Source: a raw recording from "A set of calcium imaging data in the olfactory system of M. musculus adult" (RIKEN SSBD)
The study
The authors used in vivo two-photon GCaMP imaging of sensory neurons, their axon terminals in glomeruli, and mitral/tufted cells, comparing activity during nasal airflow (natural breathing, artificial sniffing or continuous flow) and during odors at several dilutions.

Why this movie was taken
It is one trial of a series with benzaldehyde or valeraldehyde under periodic or continuous airflow, collected to compare odors and airflow patterns. This trial is labelled valeraldehyde 1:100 with periodic airflow, one artificial sniff per 0.6 s; odor, dilution and airflow are inferred from file labels (airflow also from the series' signals). The tissue is olfactory bulb, mitral/tufted cells, inferred to be their dendrites in glomeruli; GCaMP (variant not recorded) brightens when calcium rises. Both panels show the same 509 x 24 µm strip, 0.66 µm per pixel. Top: gray fluorescence, lightly smoothed. Bottom: dF/F against the mean of 47-52 s, blurred by 4 µm: black no change, red +30%, yellow +80%, white +150% or more, blue -25%, cyan -50%. The 207 frames, 0.106 s apart, each average 3 scans and cover 47.0-68.8 s of a 76 s recording. Odor onset is not recorded; about 54 s is inferred from other trials. Motion and bleaching are uncorrected.

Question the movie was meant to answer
Does calcium in this strip change with the odor or with the sniff cycle, and if so when, where and in which direction?

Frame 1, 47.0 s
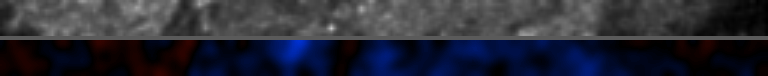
Mitral and tufted cells, the output neurons of the olfactory bulb, are being filmed where their apical dendrites probably branch into tufts inside glomeruli. In each glomerulus, axons of sensory neurons expressing one receptor type release glutamate onto these tufts, while periglomerular and other local interneurons inhibit them. Depolarization and spikes that travel back into the tuft admit calcium, which GCaMP reports. Airflow alone can drive this circuit, because sniffs deliver residual odor and, in other work, moving air excites sensory neurons partly through mechanosensation [PMC7378796]; calcium can therefore rise and fall with each sniff. Valeraldehyde, inferred to arrive near 54 s, could add excitation in glomeruli whose receptors bind it, or suppress others through lateral inhibition.

The dendrites are now in the pre-odor, airflow-only state. Finely textured GCaMP-filled neuropil runs along most of the strip, interrupted by darker gaps that may be glomerular borders or vessels. Calcium is not uniform: a broad central stretch of neuropil sits about 5% below its own 47-52 s mean, and one small patch is 15-20% below, while tissue on both flanks is within noise of its mean. The central dendrites may be between sniff-driven peaks, which would put them below a mean that includes those peaks, but one frame cannot show a rhythm.

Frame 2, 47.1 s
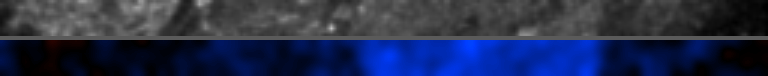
Calcium falls together across one block of mitral/tufted dendrites, probably because these tufts are in the falling phase between two sniffs. Their GCaMP signal drops from about 6% to about 18% below the baseline mean in roughly 0.1 s, and the gray fluorescence dims with it. The block is about 160 µm long and ends abruptly on one side where the neuropil itself becomes darker. Mouse glomeruli have a median effective diameter of about 78 µm [PMC12686850], so the block is probably two adjoining glomeruli or one unusually large one. Dendrites sharing a glomerulus share sensory input and local inhibition, so their calcium would be expected to fall in step as glutamate release wanes, inhibition takes hold and calcium is cleared.

The neighbouring dendrites change much less, which argues against a whole-field movement. The small patch that was lowest at 47.0 s, outside this block, is already climbing as the block falls, so it may belong to tissue with an earlier sniff phase, although one step cannot separate that from noise. A sniff-locked rhythm would require this block to rebound and fall again about every 0.6 s.

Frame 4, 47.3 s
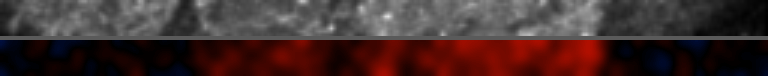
The central block of tufts has rebounded, as expected if each sniff re-excites these mitral/tufted dendrites. Their calcium climbs from about 18% below the mean to roughly 12% above it within 0.2 s, and its edge against the darker neuropil stays sharp. An adjoining territory about 85 µm long, between a dark gap and the block, rises first: it is already about 7% above its mean at 47.2 s, when the block is still about 6% below, and it holds that level as the block catches up. It is probably a separate glomerulus, whose receptor type and local inhibition give it an earlier sniff phase; in other work, the peak times of sniff-locked glomeruli differ in this way [PMC7378796].

The outermost dendrites on both flanks stay near their mean, so airflow does not drive the whole strip equally. Staggered rises make one common movement unlikely. Valeraldehyde is probably still absent, so sniffing alone appears sufficient, though a repeat near 0.6 s is still needed.

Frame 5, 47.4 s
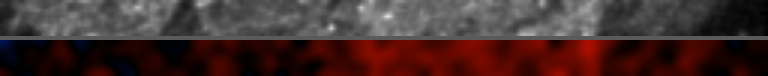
The early-rising territory beside the dark gap is now also the first to fall, so its mitral/tufted dendrites seem to run ahead of the central block in the sniff cycle. Their calcium signal drops from roughly 8-9% above the mean to about 3-4% in about 0.1 s, while the block holds at about 12% above. Leading on both the rise and the fall fits a separate glomerulus with an earlier phase. Its sensory input may wane sooner, or periglomerular inhibition may cut its excitation short, while calcium is pumped out and buffered.

The neuropil does not shift measurably with this drop, so it is a change in calcium rather than in position. Dendrites beyond the block's sharp edge rise faintly, to about 5% above their mean, which hints at a later phase but is too weak to settle from one frame. Less than one 0.6 s cycle has passed, so this phase order still needs to repeat.

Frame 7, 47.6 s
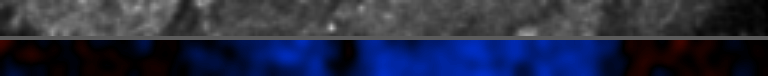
The central dendrites swing back toward a trough, as expected if calcium rises and falls with each sniff. The tufts in the block fall from about 11% above their mean at 47.4 s, through the mean at 47.5 s, to about 14% below it at 47.6 s, nearly as low as at 47.1 s. They may still be falling, which would place the full cycle close to the 0.6 s sniff interval. Sensory glutamate release is probably waning while inhibition and calcium extrusion bring the tufts down.

The adjoining territory leads again: part of it is already below its mean at 47.5 s, a step before the block. The small patch that was lowest at 47.0 s lies inside it and is low again at 47.5-47.6 s, so that patch was probably this territory's earlier trough. A narrow seam between territory and block is highest at 47.4 s and falls later than the territory, supporting a border between separate glomeruli. The flank beyond the block's sharp edge is about 5% high at 47.4-47.5 s, later than the block. A bright spot at the seam holds its place and brightness, making a focus shift unlikely.

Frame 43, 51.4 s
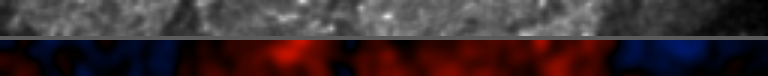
The sniff rhythm persists: the mitral/tufted dendrites of the block swing from about 19% below to about 15% above their mean, with no sign of an added odor response. The block's troughs near 47.7 and 51.3 s are six 0.6 s cycles apart, so the airflow probably still paces them. In a trial of this series with continuous airflow, the same strip shows almost no such rhythm before odor, which supports the sniff pulses as its cause.

The phase order repeats too. Tufts in the core of the territory beside the dark gap, including fine bright processes, start to rise at 51.3 s while the block is at its lowest; by 51.4 s both are above their mean. That core leads the block by about 0.1 s, and its margin toward the dark gap by less. The block rebounds within about 0.2 s but takes about 0.4 s to fall from peak to trough, as expected if sensory glutamate arrives in a brief burst and calcium is then cleared more slowly.

The flanks also follow, weakly and about 0.08 s later than the block: both are slightly raised at 51.0-51.1 s and below their mean at 51.3-51.4 s. The tissue moves by no more than about 0.2 µm, so such staggering fits glomerulus-specific input and inhibition better than movement.

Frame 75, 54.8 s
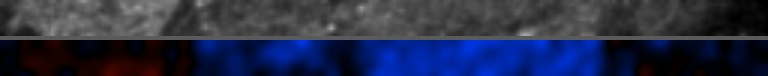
Sniffing still paces these mitral/tufted dendrites, and no odor response is evident although the inferred valeraldehyde onset near 54 s has passed. The block's tufts climb from about 22% below their mean at 54.3 s to about 13% above it at 54.5 s, then fall to about 16% below by 54.8 s. Average peaks and troughs match the earlier airflow-only sniffs, so bleaching is negligible so far. Odor has probably not yet reached the epithelium.

The adjoining territory keeps its lead of about 0.1 s, peaking at 54.4 s and returning to its mean by 54.6 s while the block stays high. Its lows at 54.2 and 54.8 s fit one 0.6 s sniff. The flank beyond the dark gap is weakly low at 54.3-54.5 s and slightly high at 54.7-54.8 s, supporting a later, weaker phase there. The block's rise again takes about 0.2 s.

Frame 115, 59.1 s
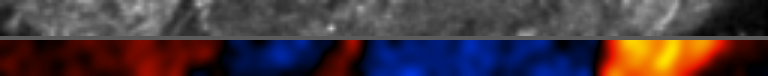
Valeraldehyde has now reached the nose, and mitral/tufted dendrites along most of the strip respond within a tenth of a second. Between 54.8 and 54.9 s calcium jumps by about 35% beyond the dark gap and by about 75% beyond the block's sharp edge, and the block lifts out of its trough; the next sniffs then divide the glomeruli by how they sustain the response. The block peaks about 115% above its mean on the first odor sniff, then about 95%, 65% and 50%, settling at 40-50% with troughs that again dip below the mean. The flank beyond the dark gap peaks at about 65% (over 80% in its centre) near 55.6 s, halves by about 57 s and is down to about 10% by 59.1 s. Falling receptor or glutamate drive, or growing inhibition, could cause both declines; in other work, glutamate input to mitral/tufted tufts adapts in some glomeruli and not in others [PMC8059884].

The territory beyond the sharp edge scarcely adapts. It passes 150% on every odor sniff and falls only to 50-75% between most later sniffs, so calcium has no time to clear, and a curved process there brightens in place. Its receptors probably bind the odor strongly.

The adjoining territory's core responds least: it peaks near 18% on the first odor sniff, then sinks to 3-9%, at or below its pre-odor peaks, although its rhythm persists. Its margins and the seam rise with their neighbours. Lateral inhibition or weaker sensory input could explain the core.

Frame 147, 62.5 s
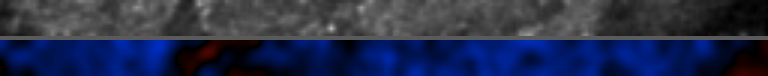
Valeraldehyde drives three more sniff responses, then its excitation collapses, probably because delivery ended. The recruited mitral/tufted dendrites beyond the sharp edge pass 150% at 59.3-59.4, 59.9 and 60.5 s, still without clear adaptation, and the block reaches about 40% on each. No odor-driven rise follows: the recruited dendrites fall to their mean by about 61.3 s and to 10-15% below it by 62.0-62.5 s with little sniff modulation, so the curved process no longer stands out. Without strong glutamate input, calcium is extruded; lingering inhibition or sensory adaptation could push it below baseline.

The block still follows the sniffs, but from a lower level: it falls to about 26% below its mean at 61.5 s, returns to about 6% below at 61.7-61.8 s, and is about 24% below again at 62.0-62.1 s. Its peaks no longer reach baseline, and its swing is little more than half that before odor, suggesting weaker sensory drive or after-suppression. The seam, raised by odor, is also about 10% low.

The adjoining territory's core dips to about 17% below its mean at 61.4 s, then recovers at once: it leads the block again and peaks at 10-12%, slightly above its pre-odor peaks, at 61.6 and 62.2 s. The far flank crosses below its mean near 61.3 s and is about 11% low by 62.5 s. Bleaching may lower the signal, but the preserved peaks argue against it as the whole explanation.

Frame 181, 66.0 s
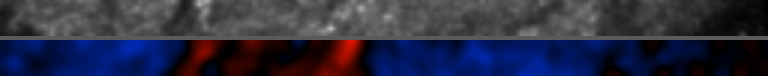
After odor, the circuit is still paced by sniffs, but the balance between glomeruli has shifted. The adjoining territory's mitral/tufted dendrites now overshoot: their peaks grow over the interval to about 18%, roughly twice the 9% before odor. At 65.6-65.7 s their calcium jumps from about 5% below the mean to about 19% above it, more along some bright processes near the dark gap, then nearly returns to the mean by 66.0 s. Release from lateral inhibition or stronger sensory drive could explain this, and bleaching cannot.

The block's tufts still follow about 0.1 s later, from about 25% below the mean at 65.6 s to about 4% below at 65.9 s. Their peaks have recovered only slightly and their troughs remain deep. The seam recovers from its post-odor dip and overshoots as well, reaching 13-15% above its mean at 65.4 and 66.0 s; it peaks after both neighbours, so it may contain dendrites with their own sniff phase.

The odor-recruited dendrites have returned closer to baseline, from about 15% low near 62.7 s to 4-12% low with weak modulation, so their post-odor dip is fading. The flank beyond the dark gap sinks to about 15% low, with little rhythm, from lingering suppression or bleaching.

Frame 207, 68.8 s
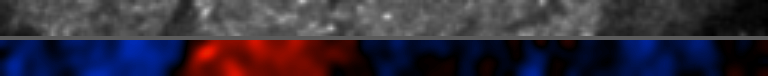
The post-odor circuit has settled into a steady sniff rhythm without visible odor drive, so airflow alone again paces these mitral/tufted dendrites. The block falls from roughly its mean at 68.3 s to about 22% below it at 68.6-68.7 s, then recovers to near the mean by 68.8 s. Its swing is about three quarters of that before odor, larger than just after odor, and is shifted downward, fitting sniff input that is recovering on top of bleaching or lingering inhibition.

The adjoining territory still leads, rising at 68.7 s while the block is lowest and reaching about 15% above its mean by 68.8 s. Its peaks stay at 15-21% through the interval, still above those before odor, so its gain probably remains raised. The seam again lags, staying about 10% high at 68.5 s as both neighbours fall.

The flank beyond the dark gap is slowly recovering, and its weak, late rhythm shows again. Both flanks are least depressed at 68.4-68.5 s, when this one is about 5% below its mean and the other is close to it. Each territory thus keeps its own phase, and the depression left after odor is fading at different rates.

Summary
Sensory axons drive mitral/tufted dendrites in glomeruli, while local inhibition and calcium extrusion pull their calcium down. From 47.0 to 54.8 s, airflow alone paced the central block at 0.60 s per cycle, from about 19% below to 15% above its mean. The adjoining territory's core led by about 0.1 s, and the flanks followed weakly, about 0.08 s late.

Valeraldehyde excited most of the strip abruptly between 54.8 and 54.9 s and drove ten sniff-locked responses, the last at about 60.5 s. The territory beyond the block's sharp edge passed 150% on every odor sniff. The block reached about 115%, then adapted within four sniffs to 40-50%. The flank beyond the dark gap peaked at about 65% near 55.6 s, halved by about 57 s and ended near 10%. The adjoining core gained only about 18% on the first odor sniff, then peaked at 2-9%.

Excitation was gone by about 61.3 s. Afterward the block and both flanks lay below their means, while the adjoining core's sniff peaks roughly doubled, from 9% to about 18%. Detector offset was not subtracted, so true fractional changes are larger than these.

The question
Yes to both. Calcium follows the sniff cycle throughout, most clearly in the block and adjoining territory, and the continuous-airflow trial examined lacks this rhythm before odor. Odor raises calcium strongly in the block, both flanks and the seam from about 54.9 to 61 s, but hardly in the adjoining core. Valve timing is inferred, yet a second valeraldehyde trial repeats the onset, the different adaptation rates and the collapse, starting about 0.3 s earlier. After odor, calcium falls below baseline in the block and flanks. Measured lateral movement is too small and poorly matched to the staggered phases to explain these changes; bleaching still limits the size of the slow decreases.

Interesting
1. Glomeruli a few hundred micrometres apart sustain the same odor very differently: one does not visibly adapt, the block loses more than half its peak in four sniffs, and the gap-side flank fades almost entirely. The contrast is clear and repeats, although the strongest responses exceed the display range. In other work glutamate input itself can adapt in some glomeruli and not others [PMC8059884], so the cause may be presynaptic. Imaging sensory terminals or glutamate with dendritic calcium, across dilutions, would test it.

2. The flank beyond the dark gap stays about 10-15% low for several seconds after valeraldehyde, then partly recovers. In a benzaldehyde trial of the same strip it is near its baseline by 64-66 s, which argues against bleaching as the main cause. Sensory adaptation or lasting inhibition could produce it. Blank-air trials and local GABA receptor block would separate them.

3. The adjoining core is weak during odor, then overshoots. The overshoot is smaller in the second valeraldehyde trial, and after benzaldehyde the territory is instead suppressed, so the effect seems to depend on odor. Release from lateral inhibition or altered sensory drive could explain it; other work found that suppression of mitral/tufted calcium usually came with reduced glutamate input [PMC8059884]. The cause remains a guess. Repeated trials, silencing of periglomerular or short-axon cells, and glutamate imaging would test it.

